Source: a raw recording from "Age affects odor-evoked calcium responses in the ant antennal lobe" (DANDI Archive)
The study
The authors image odour responses in the antennal lobe of living clonal raider ants (Ooceraea biroi) and ask whether odour coding differs between young, nurse-like workers (about two weeks old) and older, forager-like workers (about two months old). Ants received general odorants, alarm pheromones or paraffin oil solvent.

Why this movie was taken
It is one of many recordings in that comparison, not chosen for what it shows. A 20-day-old clonal line B worker was given 48% 3-hexanone, a general odorant, triggered from 2.4 to 7.4 s. GCaMP6s (brighter when calcium rises) is in Orco-positive olfactory sensory neurons, whose axons end in the glomeruli. Two-photon, right antennal lobe; up is lateral, right is anterior. Top row: mean of 4 planes 25-70 µm deep; bottom row: mean of 4 planes 85-130 µm deep. Left: fluorescence; right: dF/F against the first 3 volumes (dark grey none, brighter a rise, black a fall). 40 volumes, 1.21 s apart, 0 to 47.18 s; 0.385 µm per pixel. Only 8 of 33 planes are used; glomeruli outside them are missed. Planes are aligned in x and y only, so depth motion can cause flicker or lobe-wide mottling, and bleaching can cause slow dimming.

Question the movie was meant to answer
Does calcium in the olfactory sensory axons change around the 3-hexanone stimulus in this young ant, and if so where, when and for how long?

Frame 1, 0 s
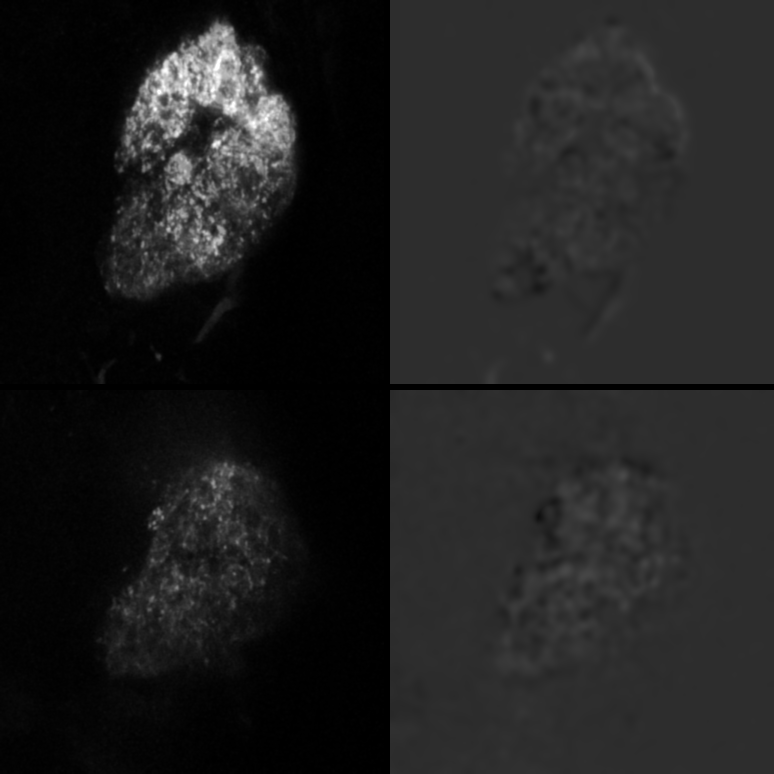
The right antennal lobe is where odour-sensing neurons of the ant's antenna hand their signals to the brain. Each sensory neuron generally expresses one odorant receptor, which forms an ion channel together with the shared co-receptor Orco, and in insects studied so far, axons carrying the same receptor usually converge on one glomerulus. There they synapse onto projection neurons and local interneurons, neither of which is labelled here. When an odorant opens the channels, spikes travel to the axon terminals and calcium enters, so GCaMP6s should brighten in the glomeruli whose receptors detect 3-hexanone. The experiment asks which glomeruli those are and how long their calcium stays raised.

The axons are now at rest, 2.4 s before the trigger. Their resting fluorescence already outlines densely packed, granular terminal fields, strongest laterally in the shallow planes and weaker toward the posterior-medial end, with an unlabelled core that probably holds other neurites or tracts. The deeper terminals look dimmer, probably in part because tissue scatters light. The dF/F map shows only faint mottling with no glomerulus-shaped rise; because this volume belongs to its own baseline, that flatness is partly built in, and the small light and dark patches probably reflect slight motion.

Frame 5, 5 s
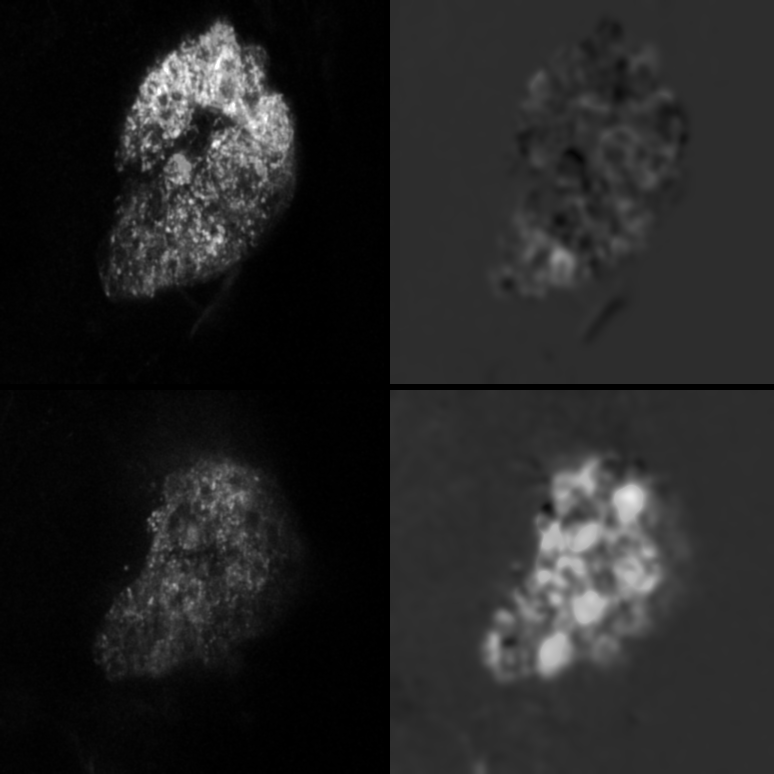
Sensory axons in several deep glomeruli have now taken up calcium, about 2.4 s after the odour trigger. In the deeper planes, compact domes of high dF/F stand out anterolaterally, near the middle of the lobe and at the posterior-medial end, among weaker patches and rings. The preceding volume, 1.2 s after the trigger, was mostly motion-like mottling, but its strongest patch, about 25% above baseline, sat exactly on the anterolateral dome, so that glomerulus may have started first. The others rose within about one volume. The delay probably combines odour travel to the antenna, spike conduction and GCaMP6s rise time.

Discrete units of unequal strength fit 3-hexanone opening several receptor types with different sensitivities. Motion alone would be unlikely to brighten whole glomeruli this strongly. The shallow axons, though brighter at rest, mostly stay near baseline except for a posterior-medial focus above a strong deep one, perhaps the same glomerulus spanning both depths. A fading filament beside the lobe suggests some depth shift, so the weaker patches remain uncertain.

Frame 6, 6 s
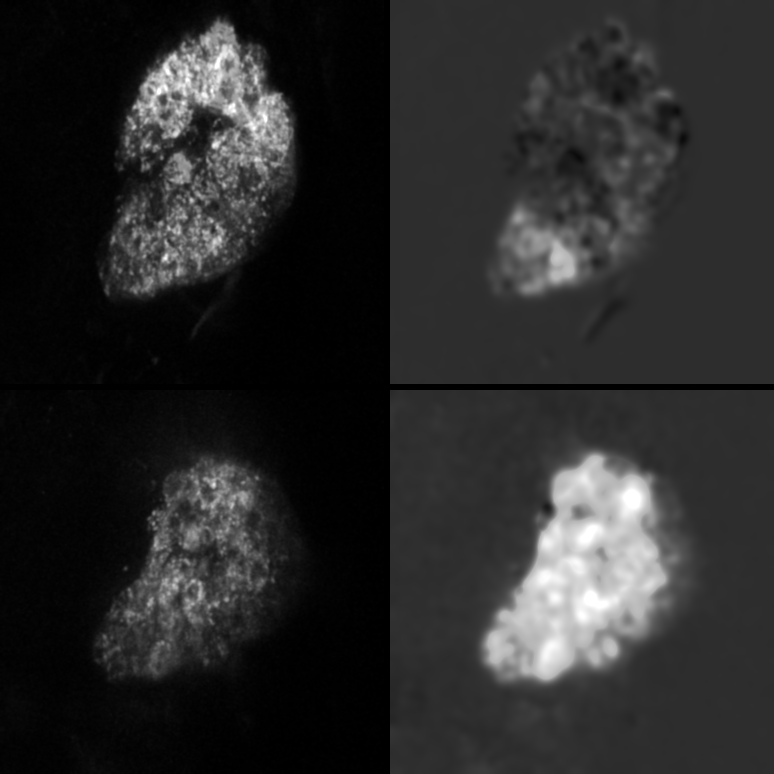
Odour-evoked calcium has climbed further and spread through almost the whole deep part of the lobe, with 3-hexanone still being delivered about 3.6 s after the trigger. The domes that rose first, anterolateral, central and posterior-medial, remain among the strongest, while the terminals between them have filled in so that few unresponsive gaps remain. This order fits the best-tuned receptors leading and less sensitive ones joining as odour accumulates at the antenna, though GCaMP6s's slow rise could also make weak early responses show late.

In the shallow planes, the posterior-medial focus has strengthened and its neighbours have joined, supporting a real response there. Most lateral axons still stay near or below baseline, so the rise is not a lobe-wide gain in calcium.

The near-continuous deep rise need not mean every glomerulus responds: scattered light blurs borders, and a depth shift, suggested by the persistently faded filament, may add to it.

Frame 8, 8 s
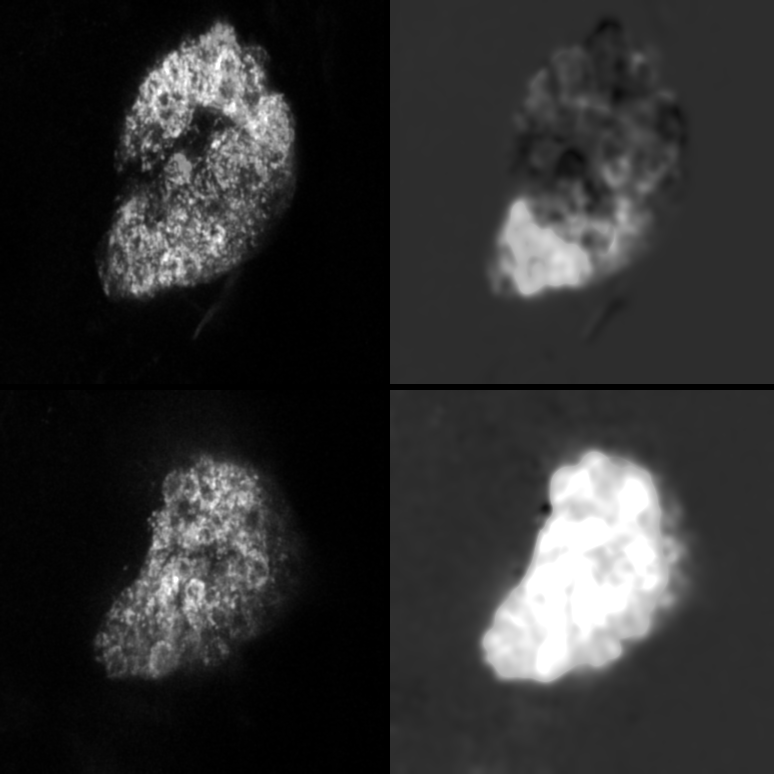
The sensory axons are still loading calcium about 1 s after the odour trigger ended. dF/F rose steadily through the last two volumes, and deep terminals are now visibly brighter in raw fluorescence too. Lingering 3-hexanone around the antenna probably keeps the receptors open, while GCaMP6s reports accumulated calcium with a lag. The deep map is approaching display saturation, so the strongest glomeruli can no longer be ranked; a weaker anterior-central patch and parts of the rim still stand apart.

In the shallow planes, the posterior-medial foci have joined into one strongly active territory with a sharp lateral edge, and weaker activity extends anteriorly along the medial side. The lateral axons remain near or below baseline despite bright resting GCaMP6s, so their receptors probably respond little to this odour.

The filament recovered at 7 s and faded again while deep calcium kept climbing, so the depth shift suspected earlier is unlikely to drive the main rise.

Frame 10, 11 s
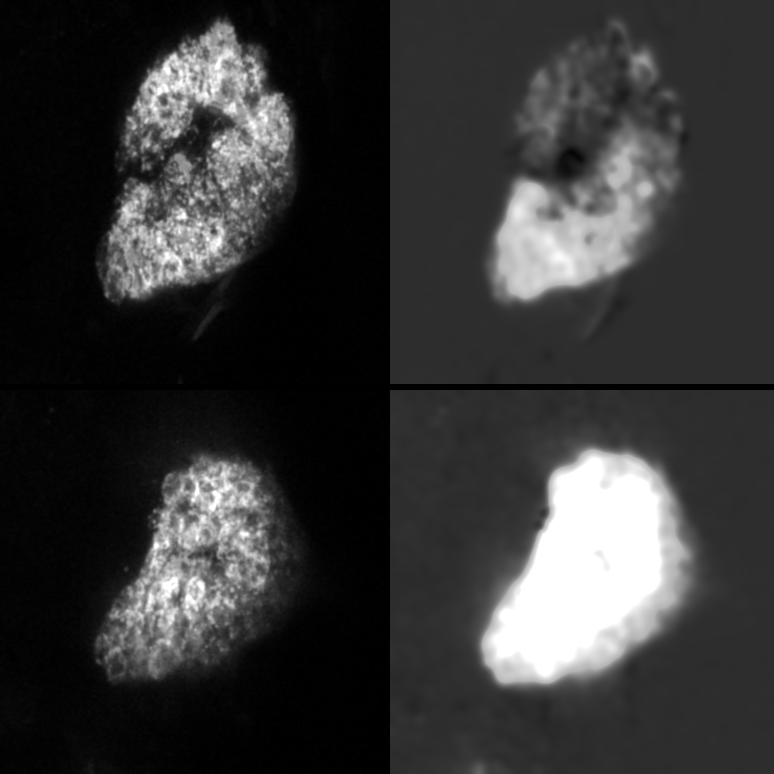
The sensory axons are still gaining calcium about 3.5 s after the odour trigger ended, longer than GCaMP6s lag alone readily explains. Residual 3-hexanone at the antenna or slow receptor closing may keep them firing; in fly sensory terminals, a 5 s odour also adds a delayed component from internal calcium stores (PMC3226658). Deep raw fluorescence reaches about five times baseline. The anterior-central patch has almost caught up, but the anterior and medial rims stay clearly lower, although display saturation hides any peak elsewhere.

In the shallow planes, recruitment has spread forward from the posterior-medial territory along the medial half, filling a gap there by 11 s and reaching small, discrete terminals farther anterior. A compact unit at the territory's lateral end, which had lagged its neighbours, also joins abruptly, doubling its dF/F from 10 to 11 s. These late terminals may belong to less sensitive receptor types. Raw texture changes little across the step, so a depth shift probably does not explain most of it.

Lateral axons now lift faintly too, by about 10-25%, perhaps a weak response. The core-side edge of one compact terminal beside the core stays below baseline while the rest of it rises slightly, a paired pattern that suggests displacement more than inhibition.

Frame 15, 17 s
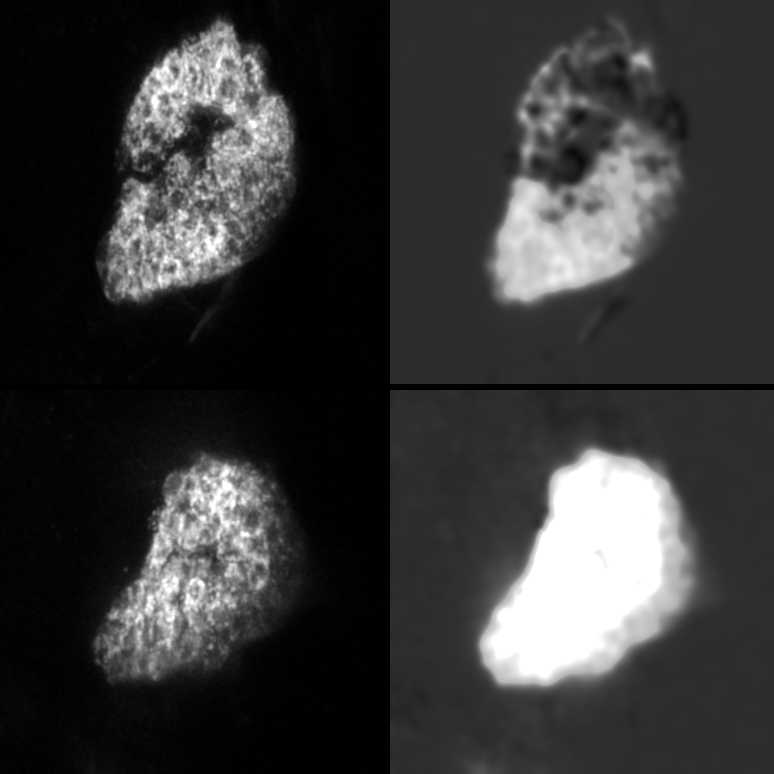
The sensory axons have passed their calcium peak, and a slow decline is just beginning almost 10 s after the odour trigger ended. Deep raw fluorescence levelled off at about 5.6 times baseline at 12-15 s, 5-7 s after the trigger ended, and is about 7% lower by 17 s; display saturation hides this in the deep map. In the shallow planes, the posterior-medial territory stays strongly raised behind its sharp lateral edge but is also slightly below its 13 s peak. The medial terminals ahead of it merged into a nearly continuous band by about 13 s and then spread little. Sustained firing, probably from residual 3-hexanone, or slow calcium clearance from the terminals could delay the fall.

The lateral axons have joined weakly. Posterior-lateral terminals gained about 35-45% by 12-15 s and remain about 30% up at 17 s, while anterior-lateral ones rose nearly 20% and are already falling back. The posterior-lateral rise forms a mesh of bright rims around cores at or below baseline. In honeybees, sensory axons branch mainly in a glomerulus's outer region (PMC4148592), so a weak response could light rims. Slight depth movement probably sharpens the mesh, but a net gain that follows the rest of the lobe in time makes some real response likely.

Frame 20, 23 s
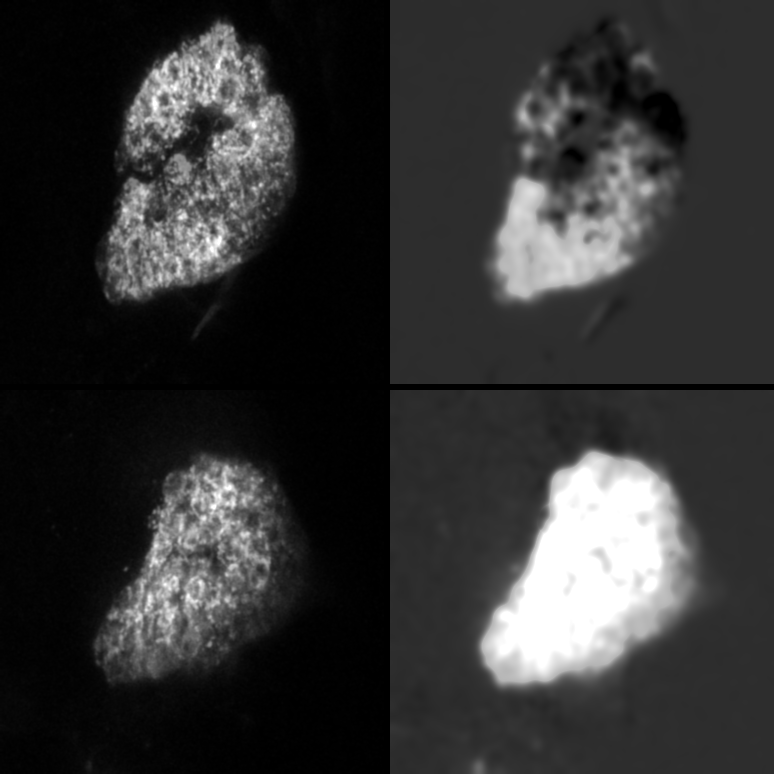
Calcium loss in the sensory axons is now clear, roughly 12-16 s after the odour trigger ended. In the shallow planes, the medial band breaks into separate patches, with gaps widening from its anterior part and inner edge, while the posterior-medial territory looks fuller and keeps its sharp lateral edge. Yet terminals that joined late keep about 60% of their own peak, much like the 64% kept by early ones, so weak responders mostly drop out of view first and no earlier receptor shut-off is needed. The late-joining compact unit at the territory's lateral end has lost the least. The breakup is gradual apart from a jump at 22 s that partly reverses, which is probably motion.

The deep axons remain strongly loaded, but their raw fluorescence dims and weaker spots emerge from display saturation by 22-23 s, so decline is visible there too.

Anterior-lateral axons, which had risen by almost 20% at 12-13 s, now sit about 8% below baseline, with one cluster at the margin darkest. A small calcium rise decaying onto a baseline lowered by bleaching or drift could do this; inhibition is also possible.

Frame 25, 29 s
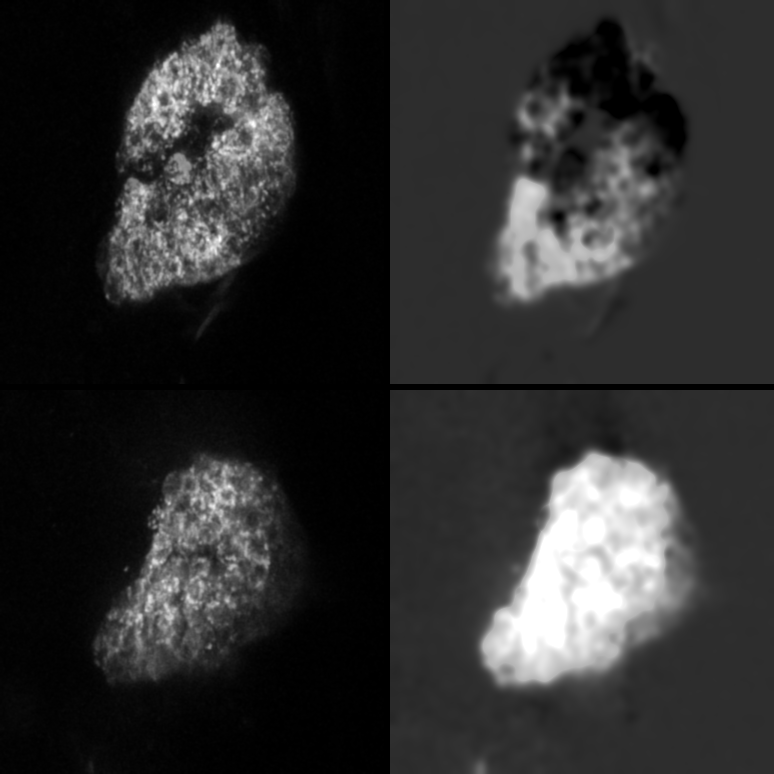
The sensory axons have lost about half of their peak calcium signal in the deep planes, about 22 s after the odour trigger ended. Raw fluorescence dims, and separate units re-emerge from display saturation. The anterior and medial rims look emptiest, while a band along the posterior side and several compact central units stay highest. The rims were weaker at the peak, however, and keep about 40-47% of it against 44-51% in the band and central units, so clearance is similar across the deep lobe and the map mainly shows which terminals responded most.

In the shallow planes, the posterior-medial territory fades to a little under half its peak and opens internal gaps, most persistently on its anterior side, but its posterior strip and sharp lateral edge hold. The compact unit at its lateral end keeps about three quarters of its own peak. Fragmentation of the territory at 27 s was mostly motion, since raw texture changed and the pattern largely returned at 28 s.

Anterior-lateral axons darken over a wider area, to about 18% below baseline. They have sunk gradually since their small rise at 12-13 s, which argues against a single jolt; decay of that rise onto a baseline lowered by bleaching or drift is the simplest reading, though inhibition remains possible.

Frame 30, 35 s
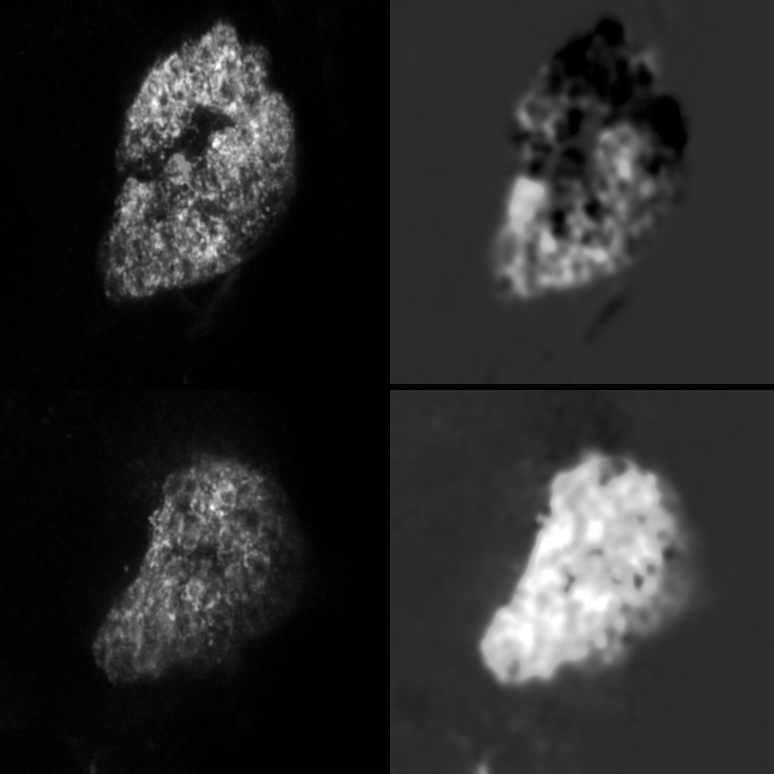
The sensory axons keep losing calcium, but most deep terminals are still well above baseline about 28 s after the odour trigger ended. Brain position seems to alternate between two states, with 29, 33 and 34 s sharing one raw texture and filament appearance and 31 and 35 s closer to another. dF/F falls within each set, so the decline is not just motion. In the deep planes, most of the posterior band leaves display saturation. The small pits among anterior-central terminals, sharpest at 35 s, may be partly motion.

In the shallow planes, the posterior-medial territory loses its continuity, and the posterior strip that had been holding now fades. One compact unit at its lateral end stays brightest. It joined late, at 10-11 s, which fits poorly with an especially sensitive receptor; slower calcium clearance or longer-lasting receptor activity in one glomerulus is likelier, and uniform bleaching would not single it out.

Anterior-lateral axons have stopped sinking and hold about 15-20% below baseline without recovering as the response wanes. That fits a lowered baseline from bleaching or drift better than odour-driven inhibition, though long-lasting inhibition is not excluded.

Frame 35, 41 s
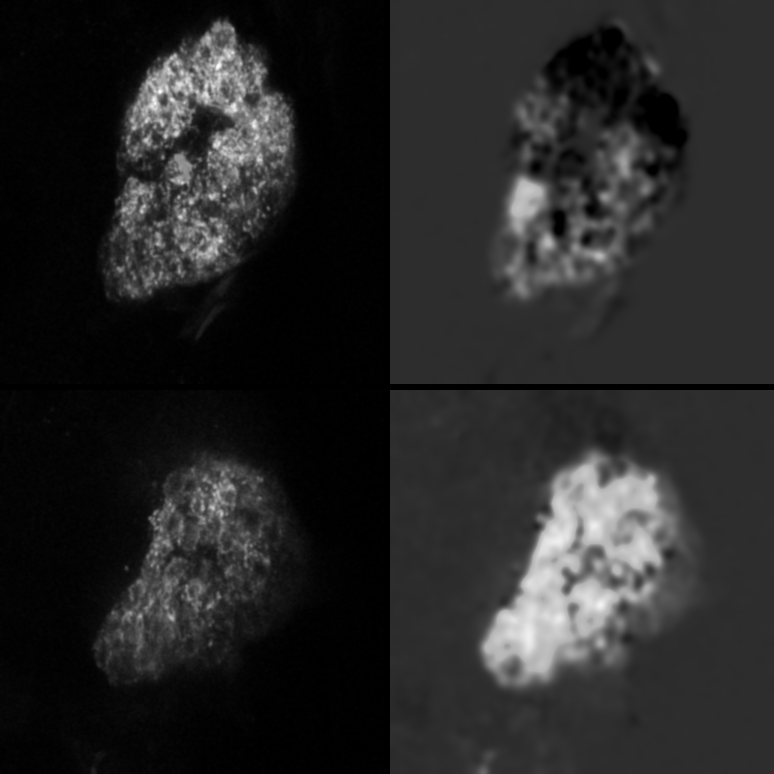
The sensory axons are still slowly losing calcium, yet about 34 s after the odour trigger ended most deep terminals remain well above baseline. Decline is slow compared with the onset, which suggests residual 3-hexanone, lasting receptor activity or slow calcium extrusion. In the deep planes, gaps widen between central and medial units while the posterior band stays among the highest. Similar central gaps and a small pit at the posterior-medial end recur in both brain positions, with 35, 38 and 41 s resembling one in the deep planes and 36, 39 and 40 s the other. Motion alone is therefore an unlikely explanation, though the abrupt central opening at 41 s is probably partly motion.

In the shallow planes, the posterior-medial territory is reduced to a patchy mesh. The compact unit at its lateral end keeps a dF/F of about 75-100% and a sharp border in both positions, consistent with a single glomerulus that sustains its response longer. Anterior-lateral axons stay level, 16-19% below baseline, so bleaching or drift remains likeliest.

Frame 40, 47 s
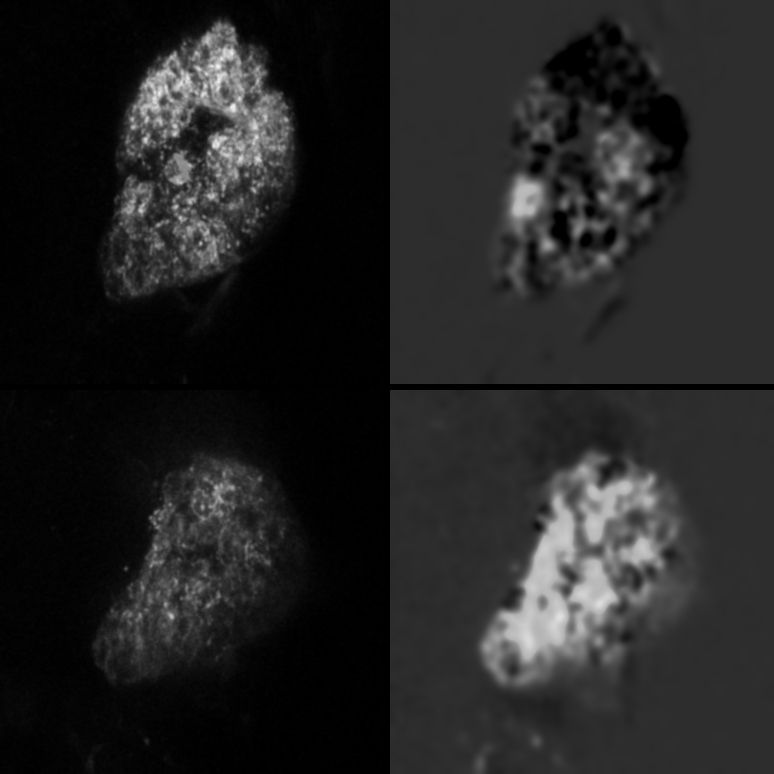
The sensory axons keep losing calcium, yet many deep terminals remain above baseline when the recording ends, with a median of about 50%, some 40 s after the odour trigger ended, so full recovery was not captured. Deep dF/F falls in both brain positions (41 to 46 s in one, 44 to 47 s in the other), breaking the anterior and medial fields into islands. The posterior band and a central unit stay highest. At the posterior-medial end, the earlier pit is now a ring around a core near baseline, perhaps a glomerulus with terminals mainly in its shell, or a silent one among active neighbours.

In the shallow planes, the posterior-medial territory has nearly recovered: about 17% above baseline at 45 s and near zero at 46-47 s, a last step that is partly a position change. The compact unit at its lateral end is about 70% above baseline, keeping nearly half of its peak, so it is clearing calcium much more slowly. Anterior-lateral axons never recover.

Overall, calcium rose within about 2.4 s of the 3-hexanone trigger, took about 11 s to peak, was strongest in the deep and posterior-medial terminals, and declined slowly. Without a solvent trial here, its odour specificity remains untested.

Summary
Odour-sensing neurons carry receptor-Orco channels in the antenna and send axons into the antennal lobe. Opening channels drives spikes, calcium enters the terminals, and GCaMP6s brightens. At rest (0 s) the axons showed no glomerulus-shaped rise. By 5 s, about 2.4 s after the trigger, several compact deep units had loaded calcium, one perhaps already starting at 4 s. The rise filled most of the deep lobe by 6-8 s and kept growing after the odour trigger ended at 7.4 s, peaking at 12-15 s.

In the shallow planes it was graded. A posterior-medial territory with a sharp lateral edge responded strongly, the medial terminals ahead of it joined by 11-13 s, and lateral axons rose only weakly and late (about 20-45% at 12-15 s). Decline began by 17 s and was clear by 20 s; most terminals, early or late, lost a similar share of their own peak. At 47 s the shallow territory was mostly near baseline except for one compact unit, while many deep terminals remained raised. Residual odour, lasting receptor activity, release from calcium stores or slow clearance could explain this.

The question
Partly answered. Axonal calcium clearly rises after the stimulus: the 0 and 8 s frames show the change, including brighter raw fluorescence in the deep and posterior-medial terminals. The rise is first clear at 5 s, is broad in the deep lobe and strongest posterior-medially in the shallow planes (8 and 17 s), and outlasts the recording in many deep terminals (35 and 47 s), so its full duration is unknown.

Display saturation hides the deep peak in dF/F, though raw fluorescence places it at 12-15 s, and depth shifts leave weak patches and exact glomerular borders uncertain. In another recording of this ant, isopropanol gave a similar broad deep and posterior-medial response; a second 3-hexanone recording was weaker and back at baseline by about 36 s. The pattern is therefore not unique to 3-hexanone, and its size and duration vary. Without solvent, airflow or solvent effects cannot be excluded, and one young ant says nothing about age.

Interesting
1. A compact shallow unit at the lateral end of the posterior-medial territory joins late (10-11 s) yet outlasts its neighbours (35-47 s), and does the same with isopropanol in this ant. It may be one glomerulus with slow calcium clearance or long-lasting receptor activity; late onset argues against a more sensitive receptor. I am fairly confident of the timing, but not the cause. A dilution series and repeated trials, tracked in the full depth stack, could test this.

2. Calcium keeps rising for 5-7 s after the trigger ends. Lingering odour would fit, as would the store-dependent second component seen in fly sensory terminals after 5 s odours (PMC3226658). I am confident of the delay, not its source. Measuring odour at the antenna with a photoionisation detector, varying pulse length and blocking calcium stores would separate delivery from neuronal persistence.

3. A sharp border divides strongly responding from lateral axons, perhaps marking glomerular clusters served by different receptor groups. I am confident of the border but unsure of its cause; it is not absolute, since lateral axons rise weakly here and more with isopropanol. Registering it to an antennal lobe atlas and testing other odorants would help. The later anterior-lateral dimming ends near 20% below baseline in all three recordings of this ant, so bleaching or drift is likely; solvent trials with depth correction could test for inhibition.

